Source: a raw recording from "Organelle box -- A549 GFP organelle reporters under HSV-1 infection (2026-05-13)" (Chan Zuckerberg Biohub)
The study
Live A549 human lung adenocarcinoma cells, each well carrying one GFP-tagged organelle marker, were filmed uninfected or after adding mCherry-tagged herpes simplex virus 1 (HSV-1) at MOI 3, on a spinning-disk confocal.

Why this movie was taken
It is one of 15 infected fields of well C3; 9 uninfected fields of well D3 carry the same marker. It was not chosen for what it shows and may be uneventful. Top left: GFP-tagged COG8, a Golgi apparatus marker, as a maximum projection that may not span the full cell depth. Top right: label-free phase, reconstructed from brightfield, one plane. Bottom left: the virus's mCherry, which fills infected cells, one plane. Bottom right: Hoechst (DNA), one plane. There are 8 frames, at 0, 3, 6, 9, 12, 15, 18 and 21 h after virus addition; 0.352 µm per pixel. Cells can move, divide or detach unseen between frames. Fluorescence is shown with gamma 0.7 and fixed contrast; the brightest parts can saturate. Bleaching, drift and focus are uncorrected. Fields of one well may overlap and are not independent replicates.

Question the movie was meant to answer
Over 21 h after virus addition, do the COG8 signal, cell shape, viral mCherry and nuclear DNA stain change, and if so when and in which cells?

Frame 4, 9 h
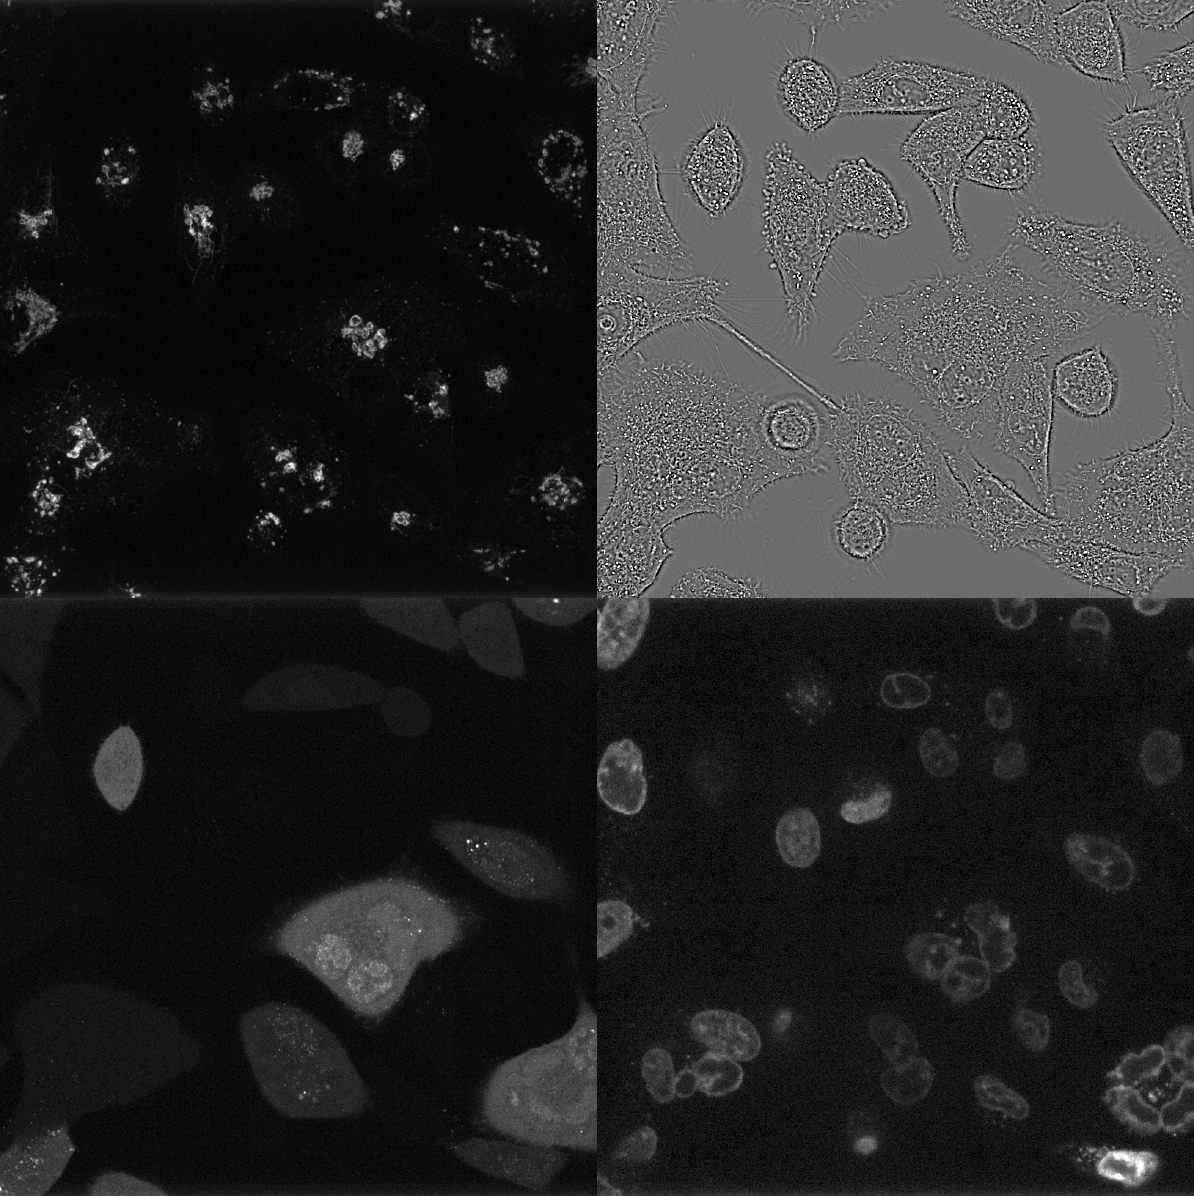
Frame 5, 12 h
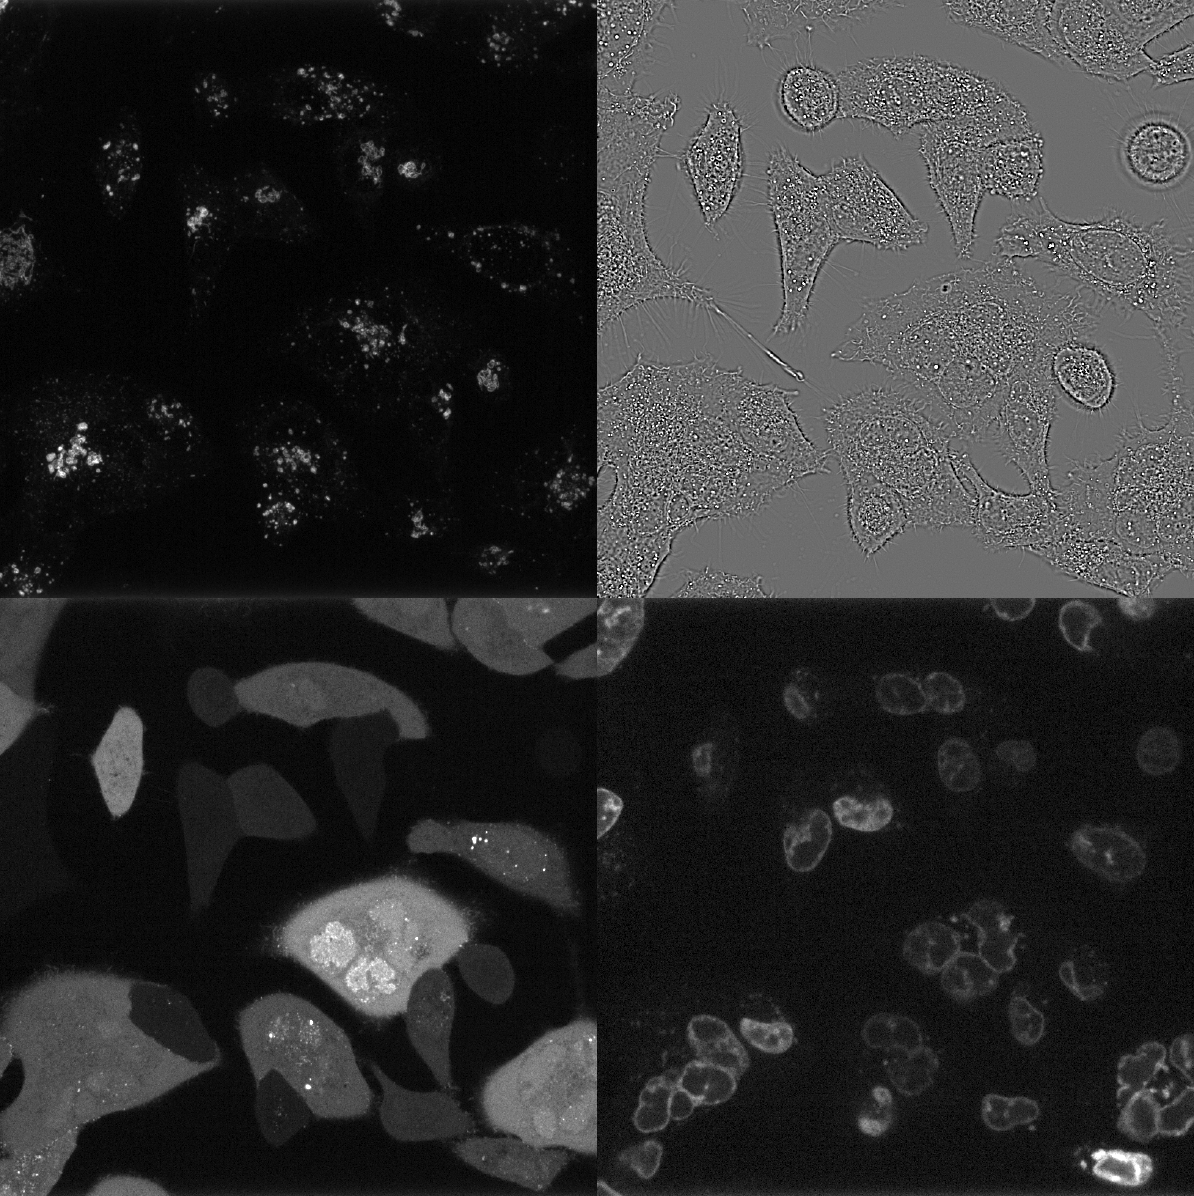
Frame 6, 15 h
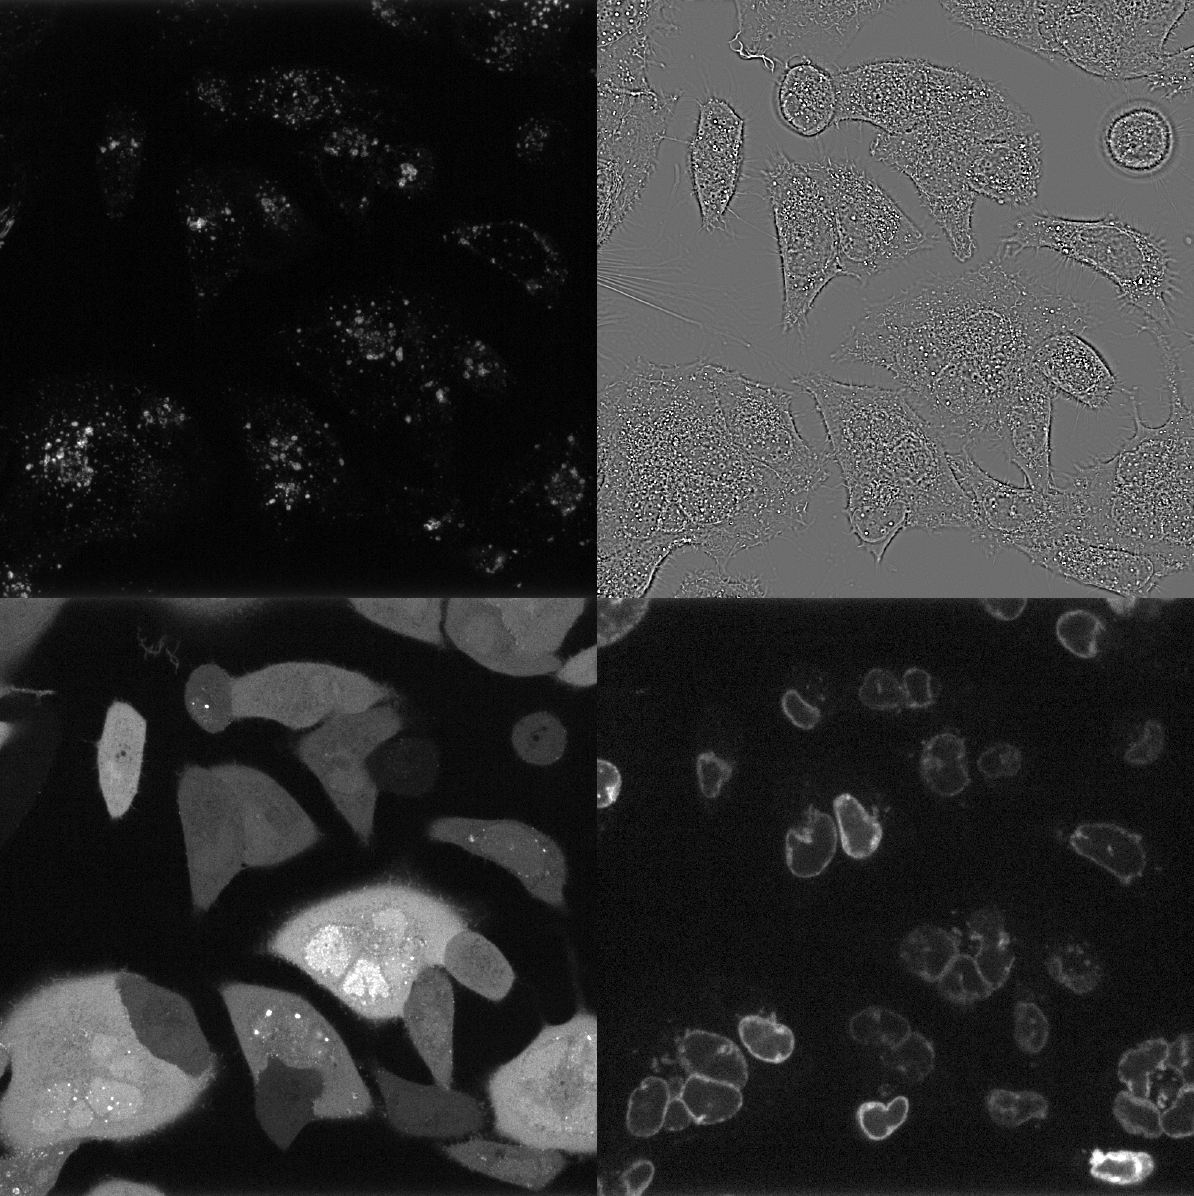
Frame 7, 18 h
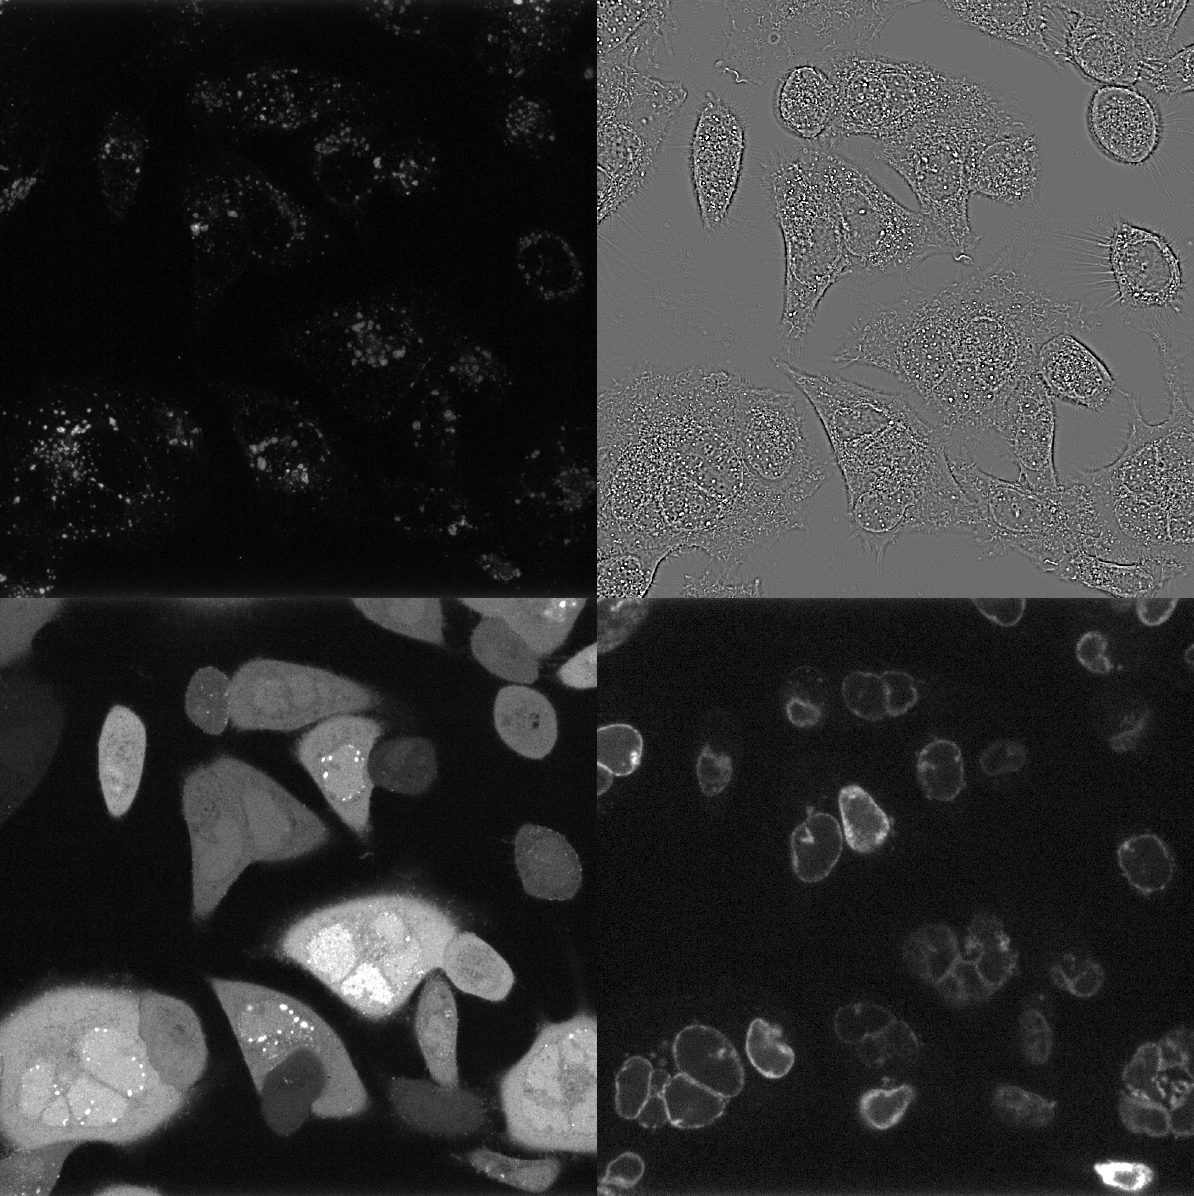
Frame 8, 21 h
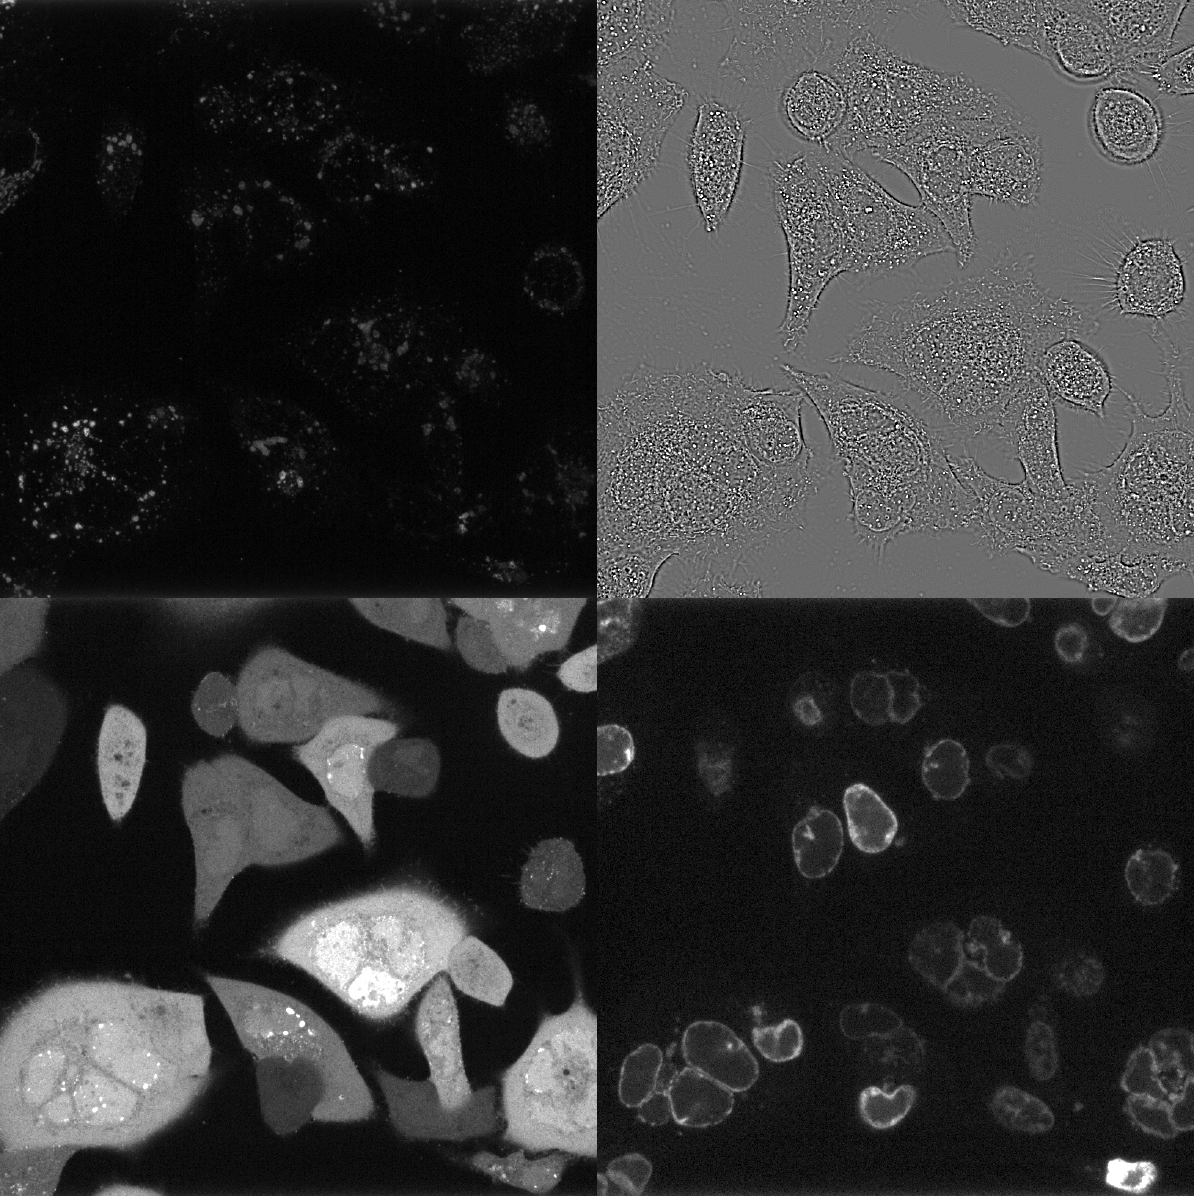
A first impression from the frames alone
Nuclei in one shared cytoplasm differ in how much mCherry they accumulate. Frames: two nuclei hold dense granular mCherry at 9-12 h while at least one neighbour in the same outline holds much less; the difference narrows but persists to 21 h. Established: HSV-1 replication compartments form inside individual nuclei from a limited number of incoming genomes. Inference: the state of viral replication may be set by each nucleus, through which genomes it received and when it joined, even though cytoplasmic viral proteins are shared. The brighter nuclei may be the originally infected ones, and the fainter ones recruited by fusion. It also suggests the reporter is not simply free mCherry, or that it binds something in the nucleus.

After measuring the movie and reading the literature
Nuclei sharing one infected cell load virus reporter unequally
In five of eight multinucleate herpes-infected outlines measured, nuclei inside the same outline held different amounts of the red viral reporter, and in the main example the nuclei that became brightest showed no nuclear signal at 6 h, when their fainter neighbour already appeared to have some.

What could not be tested comes first: there is no viral DNA label, no z-stack of the reporter, no name for the mCherry construct, and 3 h between frames. The difference between nuclei is seen; its cause is inferred.

Herpes simplex virus makes its DNA in compartments inside the nucleus, seeded by few incoming genomes. Fused cells put several nuclei in one cytoplasm. In the central syncytium two nuclei hold dense netlike mCherry at 9 and 12 h, 1.4-1.5 times the shared cytoplasm, while a neighbouring lobed nucleus reaches 1.15-1.23 times. Cytoplasm is even from side to side, the bright nuclei are not saturated then, and shifting the outlines does not close the gap. Mean levels differ 1.28-fold at 9 h. The order lasts to 21 h, but late narrowing is partly clipping, up to 60% of one nucleus.

Of eight multinucleate outlines measured in four fields of one well, five show at least a 1.15-fold difference at 9 h and three are nearly equal. They were chosen by eye, so this is no frequency estimate. Only some show dense compartments; in C_3_2 A and C_3_12 B, mCherry filling space freed by chromatin may suffice. Uninfected fields show no mCherry.

Depth remains the main rival. Even cytoplasm, different texture and persistence argue against it; the weak rim of one faint lobe at 9 h argues for it.

The first reader suggested that bright nuclei were infected first. Fusion before 6 h is likely: Golgi masses are apart at 3 h, adjacent at 6 h and merged by 9 h, under an even outline at 6 h. But at 6 h the right nucleus, probably the future-faint one, has 1.24 times cytoplasmic mCherry against 1.05 in its surrounding ring, and the future-bright pair has 1.01. Spots are densest over it but also occur around it, so they alone do not prove nuclear location. Two other outlines with 6 h readings are mixed: in C_3_12 A the mean and margination point one way and spots the other; in C_3_7 A a small lobe leads and later trails, while the larger parts swap order. That is one of three opposed, two mixed, none clearly in favour. Hoechst margination does not settle stage: its ranking changes between lobes and times in the main cell.

The reporter is probably retained by something in the compartments in the main cell, but the record does not say what it is, and aggregation of a tagged protein stays open. Differing nuclear states are expected from known biology; a time-resolved comparison in one fused cell was not found in a limited search. The observation is real and modest, and the proposed infection order is not supported.

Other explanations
1. Depth: nuclei cut at different heights by the single mCherry plane. Not testable without z. Against it: local cytoplasm equal, texture differs as well as level, order holds over five frames, faint nuclei show Hoechst rims at 12 h (N3 1.99, N4 1.90). For it: N3's rim is weak at 9 h (1.34), N3's mCherry does not anticorrelate with Hoechst at 9 or 18 h (+0.16, +0.18), and the right nucleus is dim in Hoechst at 6 h. About 15%.
2. Chromatin exclusion only: diffuse mCherry fills space that chromatin leaves. Fits C_3_2 A and C_3_12 B. Against it in the main cell: N4 has less interior Hoechst than N1/N2 at 9 h (0.047 against 0.065, 0.081) yet less mCherry. About 5% there, probably a main cause in weakly enriched cells.
3. Overlapping separate cells. Against: no mCherry step from 6 h, Golgi masses merge. About 5%.
4. Aggregation of a tagged viral protein such as VP26. Open, since the construct is unknown; fits round bright dots better than the netlike filling. Compatible with the main explanation.
5. Saturation or bleed-through: 0% saturated in N1/N2 at 9-12 h; uninfected nuclei exceed non-nuclear mCherry by at most 0.0005, against 0.049 in the main movie at 9 h.
6. Data handling: mCherry and Hoechst are single slices, not projections or averages. Gamma was inverted; the fixed black point and downscaling remain but apply to all nuclei alike. Slice choice (rival 1) and late clipping are the only routes found by which data handling could mimic it.

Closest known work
Nearest, PMC6546242 (opened, passages read): HSV-1 replication compartments form from a single-digit number of incoming genomes and mostly keep separate territories. Same: replication state set locally by genomes in a nucleus. Left as new: a comparison over time of several nuclei in one shared cytoplasm, which the passages read do not cover.
PMC5161387 (opened, passages read): per-cell mCherry tracks the number of genomes starting replication. Differs: per cell, mCherry from a CMV promoter; the searched words for syncytia and multinucleate cells gave no hit.
PMC4664988 (opened, passages read): fluorescent VP26 accumulates and aggregates in nuclei; bears on what the reporter may be.
PMC8123221 (not opened, abstract): ICP4 condenses in replication compartments.
PMC8865844, PMC8360590 (not opened, openings): nuclear autonomy in slime-mould and fungal syncytia.
No paper comparing nuclei within an HSV-1 syncytium over time was found; the search covers only titles and abstracts in open PMC, so older staining studies may be missed.

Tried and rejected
Automatic segmentation merged touching nuclei; hand ellipses used, checked by jitter. Ring cytoplasm failed for N2 near the cell edge; replaced by whole-cell median. Early 6 h ellipses in C_3_12 were misplaced and redone, though the right one still covers only part of its nucleus. A general link between Hoechst margination and mCherry was sought and not found. Spots were first read as nuclear only; the ring test shows spots around the right nucleus too. A Hoechst edge-sharpness test at 6 h did not show the right nucleus to be blurrier (1.50 against 1.30, 1.42), but noise in a dim nucleus inflates this measure, so it is inconclusive. C_3_2 B was left out of the count because its two nuclei may lie in separate cells. The last query was refused.

